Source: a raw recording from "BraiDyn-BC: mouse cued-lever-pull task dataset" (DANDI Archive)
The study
25 water-restricted, head-fixed mice were trained over 15 sessions to pull a lever with the right forelimb within 1 s of a tone and hold it for water, during wide-field imaging of dorsal cortex. Rest and sensory stimulation under anaesthesia were also recorded.

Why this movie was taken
One of many sessions collected to link cortical activity to behaviour; this excerpt was not chosen for its content. Awake female VG1-GC#127 (VGluT1-Cre::Ai162, 201 days), training day 7. GCaMP6s in excitatory neurons reports population calcium through intact skull, not single cells. Left panel: blue-excited fluorescence. Right: blue minus violet dF/F, brighter = more active, relative to each pixel's 25th percentile in the clip, -7% (black) to +29% (white); some blood-flow signal remains on vessels. Olfactory bulbs top, visual cortex bottom, left hemisphere left. 0-59.4 s, 199 frames, each averaging 9 raw frames (about 0.3 s); brief events are blurred. Motion-corrected by the authors; bleaching uncorrected; spatial scale not recorded. Tones (0.2 s): 3.9 s (missed), 11.2 and 42.2 s (successful pulls). Water: 11.3, 43.0 s. Longest lever pulls: 11.6-23.2, 43.0-51.0 s, with licking; shorter pulls and licks occur at other times.

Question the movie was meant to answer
How does activity across dorsal cortex relate to tones, lever pulls, licking, water and body movement, if at all?

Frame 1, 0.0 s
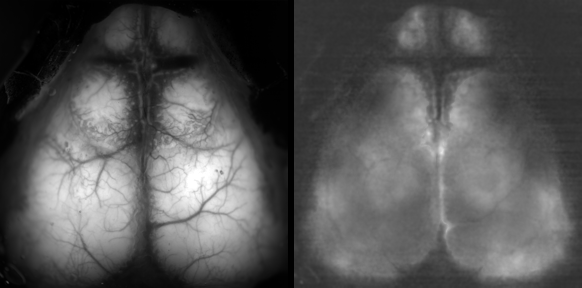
Excitatory neurons across both hemispheres of this awake mouse carry GCaMP6s, which brightens as spiking and synaptic input raise intracellular calcium. Each patch pools many cells and their processes, mostly in the upper layers, seen through intact skull. The olfactory bulbs lie in front. Behind them come frontal motor areas, the somatosensory areas, then retrosplenial cortex along the midline and visual cortex at the back, with pial vessels shadowing the tissue. From other work, tones reach cortex through the auditory thalamus, forelimb and orofacial movements engage motor and somatosensory areas, and callosal connections and shared arousal keep the hemispheres similar. The experiment asks how these areas respond as a thirsty, partly trained mouse hears a tone, pulls the lever with its right forelimb and licks for water.

Now, almost 4 s before the first tone, the cortex is awake and modestly active, without a dominant focus, as the mouse makes a brief uncued lever pull (recorded at 0.1 s). Signal is raised by roughly 10-15%, nearly symmetrically, in the olfactory bulbs, medial frontal cortex, a rounded central somatosensory territory, and posterolateral and visual cortex. This probably mixes movement-related and spontaneous activity, which one frame cannot separate. The sharp midline line follows the sagittal sinus and its branches, so it is probably residual blood signal rather than neuronal firing.

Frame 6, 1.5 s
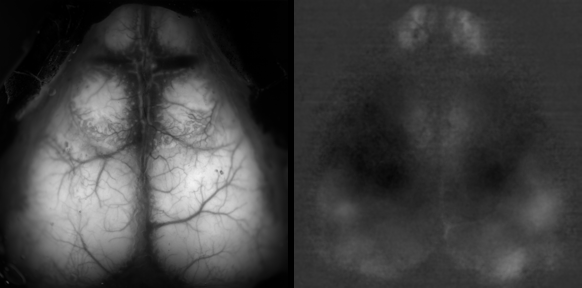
Excitatory activity across both hemispheres is subsiding after the brief uncued pull at 0.1 s and well before the first tone, so this is the end of a movement-related or internally driven state rather than a cue response. The signal falls progressively over about 1.5 s, a pace consistent with neurons firing less while GCaMP6s slowly releases its calcium. Lateral frontal cortex dims first, then the central somatosensory territory goes from about 12% above to about 5% below its baseline, more extensively on the left. The near-symmetry suggests a shared drive, probably falling arousal or the end of the pull, with thalamic and callosal connections coordinating the two sides.

The quieting is not uniform: patches in posterolateral cortex and at the back of visual cortex stay raised, strongest on the right, and the olfactory bulbs fade only partly, perhaps because sniffing still drives them. The midline sinus signal faded within 0.6 s of the pull, quicker than activity-driven blood flow usually changes, so venous blood displaced by the movement, or a slight brain shift, is a likelier source than neurovascular signalling.

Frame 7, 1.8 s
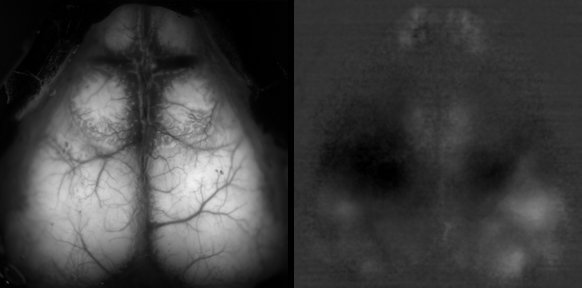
Left and right cortex are now diverging, still about 2 s before the first tone. Over 0.3 s, excitatory activity in the left somatosensory territory sinks further, while a posterolateral patch on the right brightens and spreads toward the midline. Its left counterpart stays weak, and left visual cortex fades toward baseline as a right visual focus persists.

A uniform fall in arousal would not readily produce a rise beside a deepening trough, which weakens my shared-drive explanation. Local recurrent excitation or one-sided sensory input, perhaps from the whiskers or body, could sustain the right patch, but without tracked movement I can't tell these from a spontaneous event. The left trough probably reflects reduced firing and input, with GCaMP6s's slow calcium release making it appear later than the firing change; incomplete blood-flow correction could also contribute.

The olfactory bulbs dim on both sides, so any sniff-related drive is probably waning, while medial frontal cortex barely changes.

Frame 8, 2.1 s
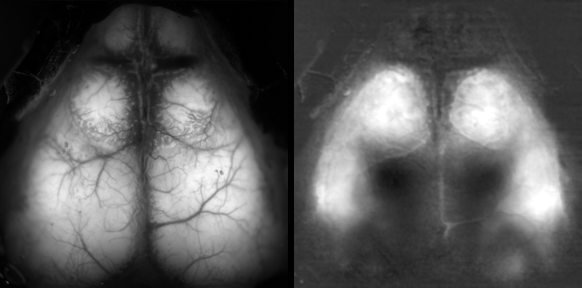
Excitatory neurons in frontal motor cortex and along the lateral somatosensory margin of both hemispheres have fired together, an abrupt, near-symmetric burst about 1.8 s before the first tone. Signal there rises from near or below baseline to 20-29% within 0.3 s, fast enough for strong synchronous spiking reported by GCaMP6s. The left-right divergence I described was therefore brief: part of the left trough's lateral territory has joined the burst, and the right posterolateral patch now has a left counterpart.

Medial somatosensory cortex stays below baseline on both sides, and retrosplenial and most visual cortex remain quiet, so this is not uniform arousal. No lick or lever pull is recorded in this frame, so the burst is preparatory, linked to an unrecorded facial or whisker movement, or abnormal. Some GCaMP6 lines have brief, bilaterally symmetric events above 10%, largest in frontal, motor and somatosensory cortex, that match interictal spikes in field potentials (PMC5604087). VGluT1-Cre::Ai162 is not among the genotypes tabulated there, but other sessions of this mouse contain bursts of almost the same shape, some far from any recorded lick or pull. The scene cannot decide between these readings.

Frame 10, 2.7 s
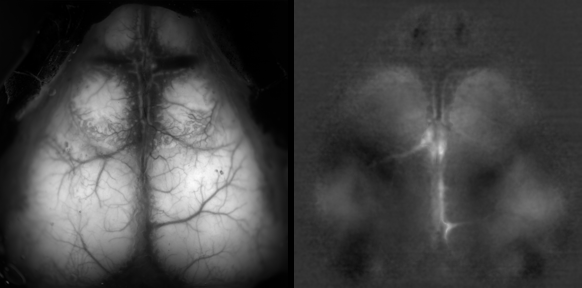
The frontal and lateral burst was brief: synchronous firing has largely stopped, and excitatory neurons are clearing calcium as the mouse begins to lick (contacts from 2.8 s), still 1.2 s before the first tone. Both hemispheres lose signal together, roughly half of it in the first 0.3 s, then approach baseline. GCaMP6s decays slowly, so spiking probably ended around the peak; incomplete blood-flow correction could make the fall look steeper. The large burst therefore precedes these licks, and frontal activity is falling while tongue contact is under way, so it cannot be sensory feedback from them.

Weak activity outlasts the burst in frontal cortex and the posterolateral patches, while lateral visual cortex falls below baseline. The medial somatosensory trough becomes shallower as low signal spreads into the lateral territory just vacated by the burst.

The sagittal sinus and a left tributary brighten as licking starts, in the uncorrected fluorescence as well, while nearby cortex hardly rises. Blood pushed through or out of the vein by jaw and body effort would lighten its shadow in this way, so the line is better read as a mechanical mark of licking than as cortical firing.

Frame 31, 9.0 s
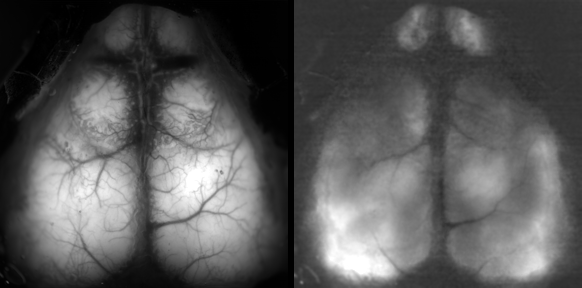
Excitatory neurons across most of dorsal cortex have entered a broad active state about 2 s before the next tone, after an uncued lever pull (6.9-7.7 s) with licking, so no cue was needed.

The missed tone at 3.9 s did coincide with a response: visual cortex rose by about 10% on the left and 7% on the right within one frame, with the olfactory bulbs, and faded by 4.8 s. In other mice, sounds drive visual cortex through small movements they evoke (PMC9905016), which would fit a tone heard but not acted on; coincidence is possible. The right somatosensory patch had risen earlier, just after the licks.

By 5.4 s nearly the whole cortex fell far below baseline, when body movement was about a third of the session average. With the pull, frontal and forelimb somatosensory cortex recovered, then lateral cortex reached 16-18% by 8.4 s, after release. Left visual cortex now leads at 27%, alongside the right somatosensory patch and bulbs, perhaps with arousal and sniffing. The sinus flared only with the 6.6-7.4 s licks and faded after them, again a mark of movement.

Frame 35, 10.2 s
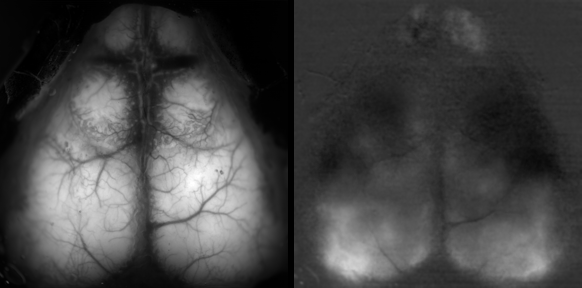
The broad active state is ending in a front-to-back sequence, about 1 s before the second tone, so excitatory neurons are quieting without a cue. Posterolateral and visual cortex, especially on the left, and the right somatosensory patch still rose to a peak at 9.3-9.6 s while left lateral frontal cortex was already dimming. Both lateral frontal areas fell below baseline by 9.9 s, and lateral somatosensory cortex followed by 10.2 s. Recruitment had also begun in frontal and lateral areas, so posterior cortex appears to trail in both directions, which argues against a single global arousal signal acting everywhere at once.

The lever had been released at 7.7 s and the last lick was at 8.2 s, so motor and orofacial drive probably lapsed first, while posterior activity peaked more than 1 s after the last contact. Body movement stayed above the session average, so postural or whisker movement could still have contributed. The anterior trough suggests reduced firing, though a delayed blood-volume rise could deepen it. A small left anterolateral somatosensory focus, where forelimb cortex should lie, stood out briefly at 9.6 s as its surroundings quieted. The olfactory bulbs fade too, the left faster, consistent with waning sniffing.

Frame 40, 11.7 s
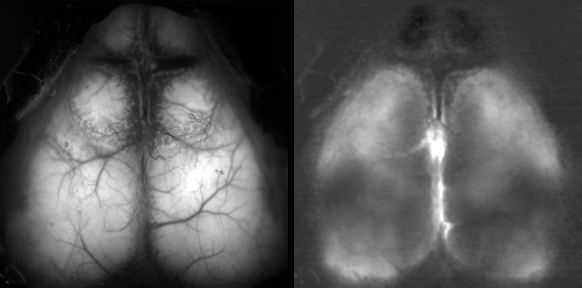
Excitatory neurons went through two recruitments around the second tone, and only the later one can be a response to it. By 10.8 s, about 0.4 s before the tone, medial frontal cortex and the lateral somatosensory margin had risen within one frame, strongest on the right (12 and 17-20%). Lick contacts begin at 10.9 s, so this is probably the start of licking or its preparation: the mouse was already licking when the tone came. Both areas had partly faded by 11.1 s; left visual cortex rose a further 5% in the frame containing the tone, the right did not.

After the tone and water (11.2 and 11.3 s), activity moved. A left anterolateral somatosensory focus stood out at 11.4 s (13% against 6% on the right), as expected of forelimb cortex if the right forelimb was moving the lever. By 11.7 s anterolateral frontal and orofacial cortex reached 12-18% on both sides, fitting licking and the pull; reward and tone overlap too closely to separate. The earlier posterolateral patches are back near baseline.

The olfactory bulbs were below baseline from 10.5 s, before the first lick contact, so licking alone does not explain their dip. The sinus brightened as licking began and stays bright.

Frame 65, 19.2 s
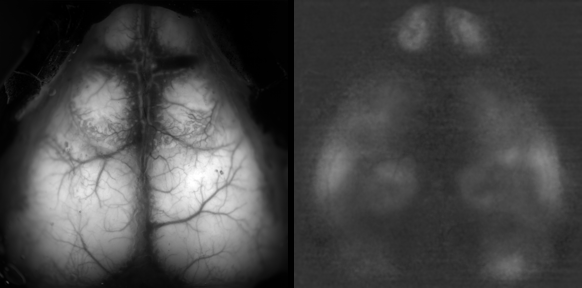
Excitatory neurons no longer sustain the broad frontal and orofacial response, even though the lever stays pulled throughout. That signal is already weaker by 12.9 s and nears baseline by about 15.6 s, while licking is still recorded, so the strong recruitment probably accompanied pull onset, reward and early licking more than holding itself. Central somatosensory patches emerge instead by 12.9 s, stronger on the left (14 against 8%), and persist weakly. Their position suggests limb or trunk feedback from the held posture, although bilateral activity argues against right-forelimb input alone.

Visual cortex rises abruptly on both sides at 15.9 s, about 4.3 s after the sustained pull began, reaches 22% on the right by 16.5 s, then fades to a small right focus. No tone, water or lever change marks it; an arousal shift, visual input or a change in licking could explain it.

Lateral, probably barrel, cortex lies close to baseline for most of the hold, then activates on both sides from 18.6-18.9 s to about 10%. The olfactory bulbs recover earlier, by about 17.4 s. Sniffing and whisking are coordinated in rodents (PMC4887653), so renewed exploratory movement is plausible. The sinus signal comes and goes, then stays near baseline after 18.0 s; the record gives this lick bout only as one span, so pauses in licking are possible.

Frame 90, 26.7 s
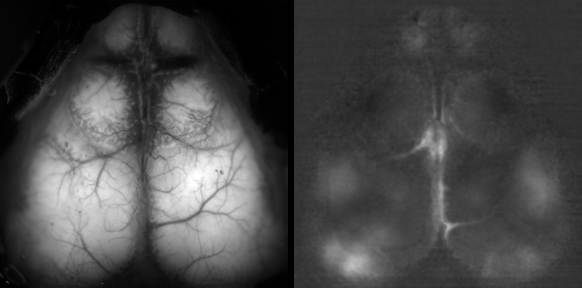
Excitatory activity shifts into central somatosensory cortex as the long pull nears its end, then spreads to lateral cortex as the lever is released. The barrel-area signal wanes by 21.6 s while the central patches strengthen on both sides to 12-16%. By 22.8 s, about 0.4 s before release, the right patch has become the larger, so the left bias during the hold does not last. Right-forelimb feedback should favour left cortex, so trunk or hindlimb input from a postural adjustment seems more likely.

With release at 23.2 s, left forelimb cortex and both barrel areas rise, the latter to 15-18% at 23.7 s, after the last recorded lick. Letting go and shifting posture or whisking are plausible drives. Activity reaches visual cortex by 24.0-24.3 s, strongest on the right, and collapses by 25.5 s as body movement falls to about 0.6 of the session average; frontal and anterolateral cortex drop below baseline, leaving paired lateral foci. At 26.7 s a left visual focus emerges as the mouse starts to lick (26.6 s) and pull (26.8 s) without a tone or water.

The sinus, dark since the licks stopped, brightens within this same frame, fitting a mechanical mark of licking rather than local firing.

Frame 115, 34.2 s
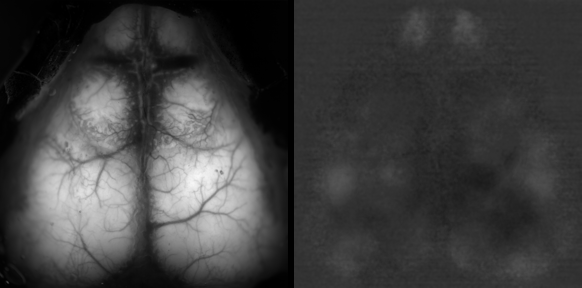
Excitatory neurons are broadly recruited during an uncued lever pull (26.8-28.0 s) with licking, then fall into a deep local trough as the animal goes still. By 27.3-27.9 s both hemispheres are active, most strongly in the right barrel area (above 20%) and visual cortex, so neither tone nor water is needed for this state. Visual cortex drops out first: by 29.1 s, as licking ends and a second short pull finishes, its signal has largely collapsed while lateral frontal, barrel and central somatosensory areas stay active. Posterior cortex therefore does not always trail, as I inferred from the 9-10 s episode.

By 30.6 s the central somatosensory patches are about 7% or more below baseline on both sides, as right visual cortex also sinks. Body movement then averages only a tenth of the session mean (30-32 s), so lost limb and body feedback is the simplest explanation, although adaptation or delayed blood volume may deepen the trough.

Frontal and anterolateral cortex reactivate during another uncued pull with licking (32.0-32.9 s), highest at 32.7 s and fading by 33.0 s; the olfactory bulbs dip in the same interval, perhaps because licking alters sniffing. The sinus flares with those licks. By 34.2 s cortex is nearly at baseline, with weak lateral foci, and the bulbs have recovered.

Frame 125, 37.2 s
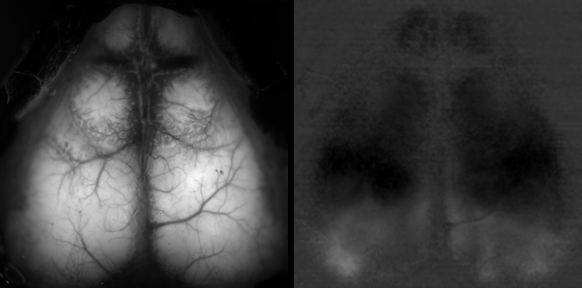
Excitatory neurons in somatosensory cortex fall below baseline twice while the mouse is nearly still, with body movement at 0.3-0.5 of its session average. The central patches sink on both sides by 34.8 s and deepen by 35.1 s as right visual cortex alone brightens. The second trough is widest at 36.9 s, when barrel, frontal and left visual cortex are all low; visual and adjoining retrosplenial cortex rise only in the next frame, 37.2 s, strongest laterally on the left. Visual and somatosensory activity can therefore separate, but do not simply mirror each other. Lapsed body and whisker drive fits the somatosensory fall. Little somatosensory firing preceded the first trough, so adaptation is an unlikely cause of it.

Between the troughs, frontal cortex reactivates bilaterally at 35.7 s during a short lick bout (35.4-35.9 s), and forelimb somatosensory cortex follows at 36.0-36.3 s, after a brief uncued pull at 35.9 s, slightly stronger on the left as right-limb feedback would predict. The sinus and its tributaries flare with those licks and are gone by 36.3 s. The olfactory bulbs stay low.

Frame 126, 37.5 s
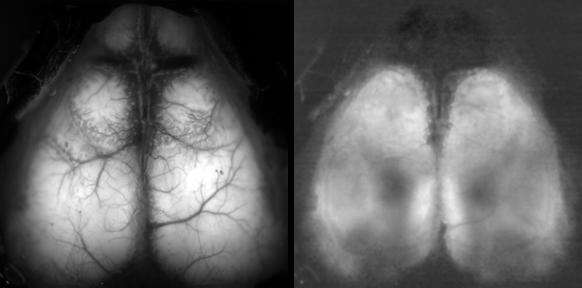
Excitatory neurons across nearly all of dorsal cortex fire together within 0.3 s, abruptly ending the somatosensory trough about 4.7 s before the next tone. Frontal motor cortex jumps from below baseline to about 20% on both sides, and retrosplenial cortex forms paired bands along the midline at 22-24%. Central somatosensory patches also rise from their trough but stay much weaker, as does much of visual cortex.

Lick contacts begin at 37.7 s, within this frame's averaging window, so preparation for an uncued lick, sudden arousal or a whole-body twitch could provide a common drive spread by thalamic and callosal loops. Many other lick onsets in this clip came without such a jump, however, and the frontal-lateral part resembles the burst at 2.1 s. Its speed, symmetry and size also match interictal-like events in some GCaMP6 lines, which exceed 10% and are largest in frontal, motor and somatosensory cortex (PMC5604087). Whether this mouse has such events needs field potentials. The uncorrected fluorescence rises too, so the surge is not created by the blood-flow correction, and the olfactory bulbs remain below baseline, which argues against an illumination change and strong sniffing drive.

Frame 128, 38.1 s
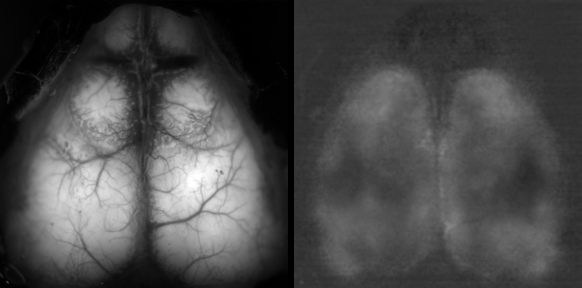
The cortex-wide surge lasts well under a second: excitatory neurons stop firing together almost as soon as they start. Frontal signal falls from about 19% to 5% and retrosplenial signal from 23% to 7% within 0.6 s. GCaMP6s usually decays more slowly, so incomplete blood-flow correction probably steepened the fall. The distinct retrosplenial bands still favour a real neuronal component. The mouse is licking (37.7-38.9 s) as the signal falls, so continued licking does not sustain the surge.

The sinus margin and the mouths of its tributaries flare at 37.8 s, beyond the brightening of neighbouring cortex, then fade. The flare comes in the first full frame of licking, as it did in earlier lick bouts, so venous blood displaced by the movement is likelier than activity-driven flow, which would be slower; in-plane brain shift is very small.

Firing does not fall evenly. A patch of lateral, probably barrel, cortex returns to about baseline on both sides, lowest on the right, while lateral frontal cortex remains near 9%. Whisker drive may have ended first, with licking helping to maintain the lateral frontal activity.

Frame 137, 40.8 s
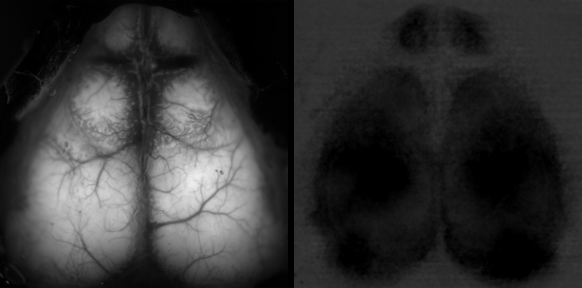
Excitatory activity passes through somatosensory cortex in sequence after an uncued movement, then falls across the whole dorsal cortex about 1.4 s before the next tone. Frontal and anterolateral areas reactivate on both sides at 38.7-39.0 s, around a brief pull at 38.8 s and the last licks of the bout, together with the front of the lateral somatosensory strip, while a patch behind it stays low, especially on the right. By 39.6 s frontal firing has lapsed, and the central somatosensory patches, strongest on the right, and the olfactory bulbs take over. By 40.2 s only paired lateral foci, perhaps barrel cortex, remain weakly active. This order fits motor and orofacial drive giving way to limb or trunk feedback and perhaps whisking, with sniffing in between.

By 40.8 s even the lateral foci are gone. Central somatosensory and visual cortex reach the bottom of the scale, and the bulbs darken too. Earlier local troughs spared some regions; this one resembles the cortex-wide low at 5.4 s. Both came when body movement averaged only 0.3-0.4 of the session mean, so stillness or falling arousal is the likeliest cause. The depth is clipped at the scale limit, and uncorrected optical change may add to it.

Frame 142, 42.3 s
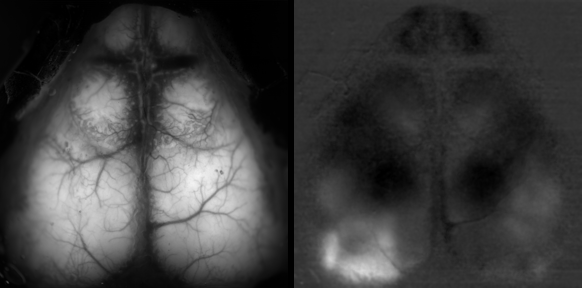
Excitatory neurons in left visual cortex fire strongly just after the third tone (42.2 s), while most somatosensory cortex stays below baseline. Left visual cortex gains about 17% in one frame and the right about 5%, the largest such rise so far; the second largest came in the frame of the missed tone at 3.9 s, and a small left-sided rise accompanied the 11.2 s tone. A response to the tone, or to small movements it provokes as described in other mice (PMC9905016), is therefore plausible. It is not dependable: tones in other sessions, including this mouse's, bring no consistent visual rise, and here its size and side vary. The active tissue forms an incomplete ring around a dimmer core, perhaps higher visual areas and part of primary visual cortex; something seen on the right or a spontaneous event remains possible. Weak posterolateral and medial frontal activity appears on both sides and could include auditory input or pull preparation.

Before this, the cortex-wide trough lifted partly at 41.1 s as the sinus flashed, around a single lick at 41.0 s, then returned, deepest in lateral cortex by 41.7 s. A small movement was enough to lift it briefly, which makes a slow blood-volume cause unlikely. The bulbs stay low, and strong forelimb recruitment has not yet appeared.

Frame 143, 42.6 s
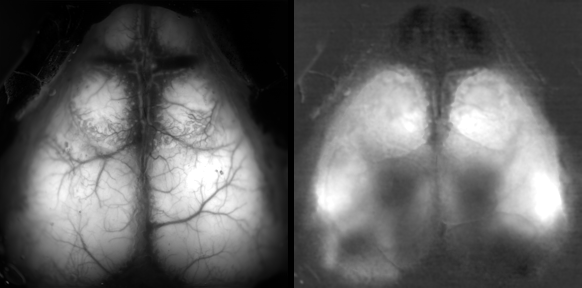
Excitatory neurons in frontal motor cortex and along the lateral somatosensory margin of both hemispheres fire together about 0.4 s after the tone and 0.4 s before water. Reward therefore cannot cause this rise, which partly separates effects that overlapped at 11.7 s. Medial frontal cortex goes from below baseline to above 20% and the posterolateral foci to nearly 30% within one frame, as licking starts (contacts from 42.7 s) and before the lever is pulled. Preparation or early movement is one reading, and the bilateral pattern suggests arousal, postural or orofacial drive rather than a right-forelimb command alone.

The burst has almost the same shape as the one at 2.1 s and shares the frontal part of the 37.5 s surge, neither of which followed a tone. This mouse thus produces the pattern without a cue, perhaps as the interictal-like event raised there, and one occurrence after a tone does not establish a tone response.

Central somatosensory patches rise above baseline but stay much weaker, while the left visual response falls by about half, leaving a dimmer core. That loss outpaces typical GCaMP6s decay, and sharp vessel-edged boundaries in frontal cortex suggest some residual optical contribution. The bulbs remain low, so the rise is not field-wide.

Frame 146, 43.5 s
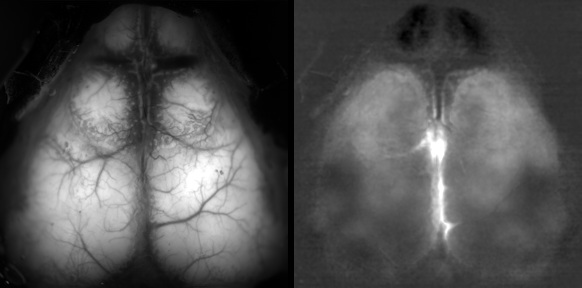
Excitatory neurons end their frontal-lateral burst as the lever pull and water begin (both 43.0 s), and activity shifts from medial frontal and posterolateral areas toward anterolateral and central somatosensory cortex. Frontal and lateral signal is already falling by 42.9 s, although 0.3 s averaging blurs its order relative to pull and reward. The central patches, already weakly above baseline, climb to about 10% on both sides by 43.5 s, while posterolateral and probably barrel cortex return nearly to baseline. Limb and trunk feedback from pulling probably takes over, with licking contributing anterolaterally.

Frontal-lateral activity also gave way to anterolateral activity around the 11.2 s tone, but that first rise was about half as large in medial frontal cortex and had begun before the tone, with licking. The shared part is thus better tied to licking and pulling than to the cue. Here the anterolateral response is weaker (about 13 against 15-18%), so reward does not evoke a fixed amplitude.

The bulbs briefly near baseline, then darken, perhaps as licking alters sniffing. The sinus and its tributaries flare by 42.9 s and stay bright while the mouse licks, as in earlier bouts, suggesting venous blood displaced by the movement.

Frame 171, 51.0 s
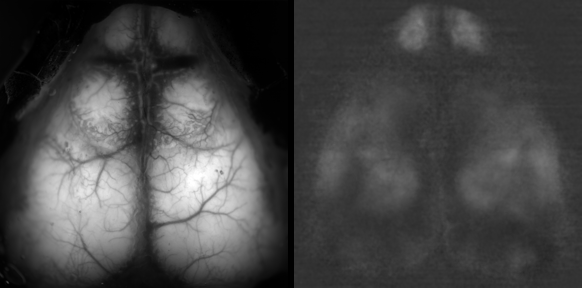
Excitatory neurons repeat much of the sequence seen during the first hold, suggesting it belongs to this behaviour rather than to chance fluctuations. The frontal and anterolateral response nears baseline by 44.7 s, while central somatosensory patches persist to release at 51.0 s. The left patch leads at 45.9 s (13 against 7%), with an anterolateral extension that fits right-forelimb feedback; the right is larger by 47.4 s, so postural or trunk input probably takes over. Body movement on the load sensor stays above the session average throughout.

Visual cortex again rises on both sides, at 47.1 s, about 4.1 s after pull onset against 4.3 s in the first hold. The close timing suggests a shift in licking, posture or arousal at a similar stage of the bout, though two trials cannot settle this. The olfactory bulbs recover by 46.8 s. Lateral, probably barrel, cortex rises only briefly with them, and becomes steadily active on both sides from 50.1 s, about 0.9 s before release; in the first hold it did so more than 4 s before, so release cannot be its trigger. Renewed sniffing, then whisking, would fit.

The sinus signal fades late in the hold, so the sustained pull alone does not maintain it.

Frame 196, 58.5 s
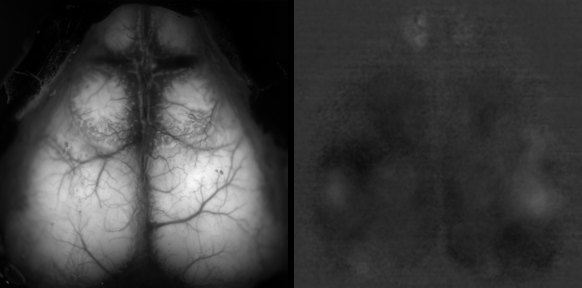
Excitatory neurons rise briefly at lever release, quiet, then are recruited again by an uncued pull with licking, so neither cue nor reward is required for that pattern. At 51.3-51.6 s lateral and forelimb somatosensory cortex climb to 8-11%, as they also did after release at 23.2 s, which suggests that letting go, with its limb and postural feedback, engages them. The central patches then fade by 52.2 s and fall below baseline by 53.1 s, when body movement averages only 0.2 of the session mean.

The mouse licks from 53.5 s and pulls from 53.7 to 56.5 s. Frontal and somatosensory cortex become broadly active on both sides at 53.7-54.3 s, while visual cortex stays quiet except for a right focus. By 56.1 s medial frontal cortex has dimmed, leaving central patches and the olfactory bulbs active, consistent with postural feedback and sniffing, and lateral and central cortex lift slightly again at this release. The sinus flares in the same frame as the recruitment, with the licks.

By 58.5 s most cortex is quiet again and the bulbs have faded. Paired posterolateral foci remain, as they did at 53.4 s; their repeated survival in quiet cortex makes a barrel label uncertain, since auditory or association cortex could contribute.

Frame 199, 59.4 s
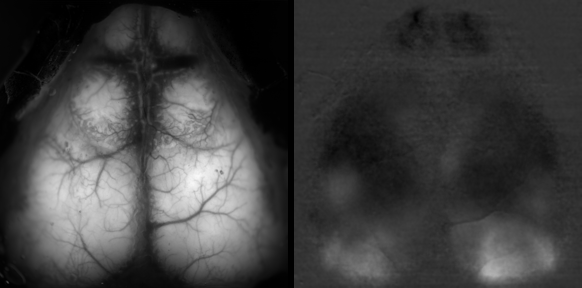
Excitatory neurons in visual cortex become active on both sides as somatosensory cortex quiets, with no tone, lick or pull for about 3 s and body movement at 0.2 of the session average. The same separation appeared in the still period at 37.2 s, so visual cortex can be active when limb, whisker and orofacial drive is absent. On the right, two bands flanking a dimmer core rise from below baseline to about 5% by 58.8 s, then reach 10-14% and partly fill in by 59.4 s; the left rises more weakly. The bands resemble the incomplete ring at 42.3 s, perhaps primary visual cortex edges and higher visual areas. Their return without a tone shows that this layout does not need one, though it does not rule out a tone response at 42.3 s. The sharp front edge on the right follows a large vein, so vessel shadow or residual blood signal may exaggerate that border.

Lateral somatosensory cortex is lowest at 59.1 s, about 7% below baseline, and lifts as the trough spreads medially. The bulbs fall below baseline too, so whisker, orofacial and sniffing drive has probably lapsed together. The left posterolateral focus survives behind this trough while the right fades, which leaves auditory or association cortex as candidates besides barrel cortex.

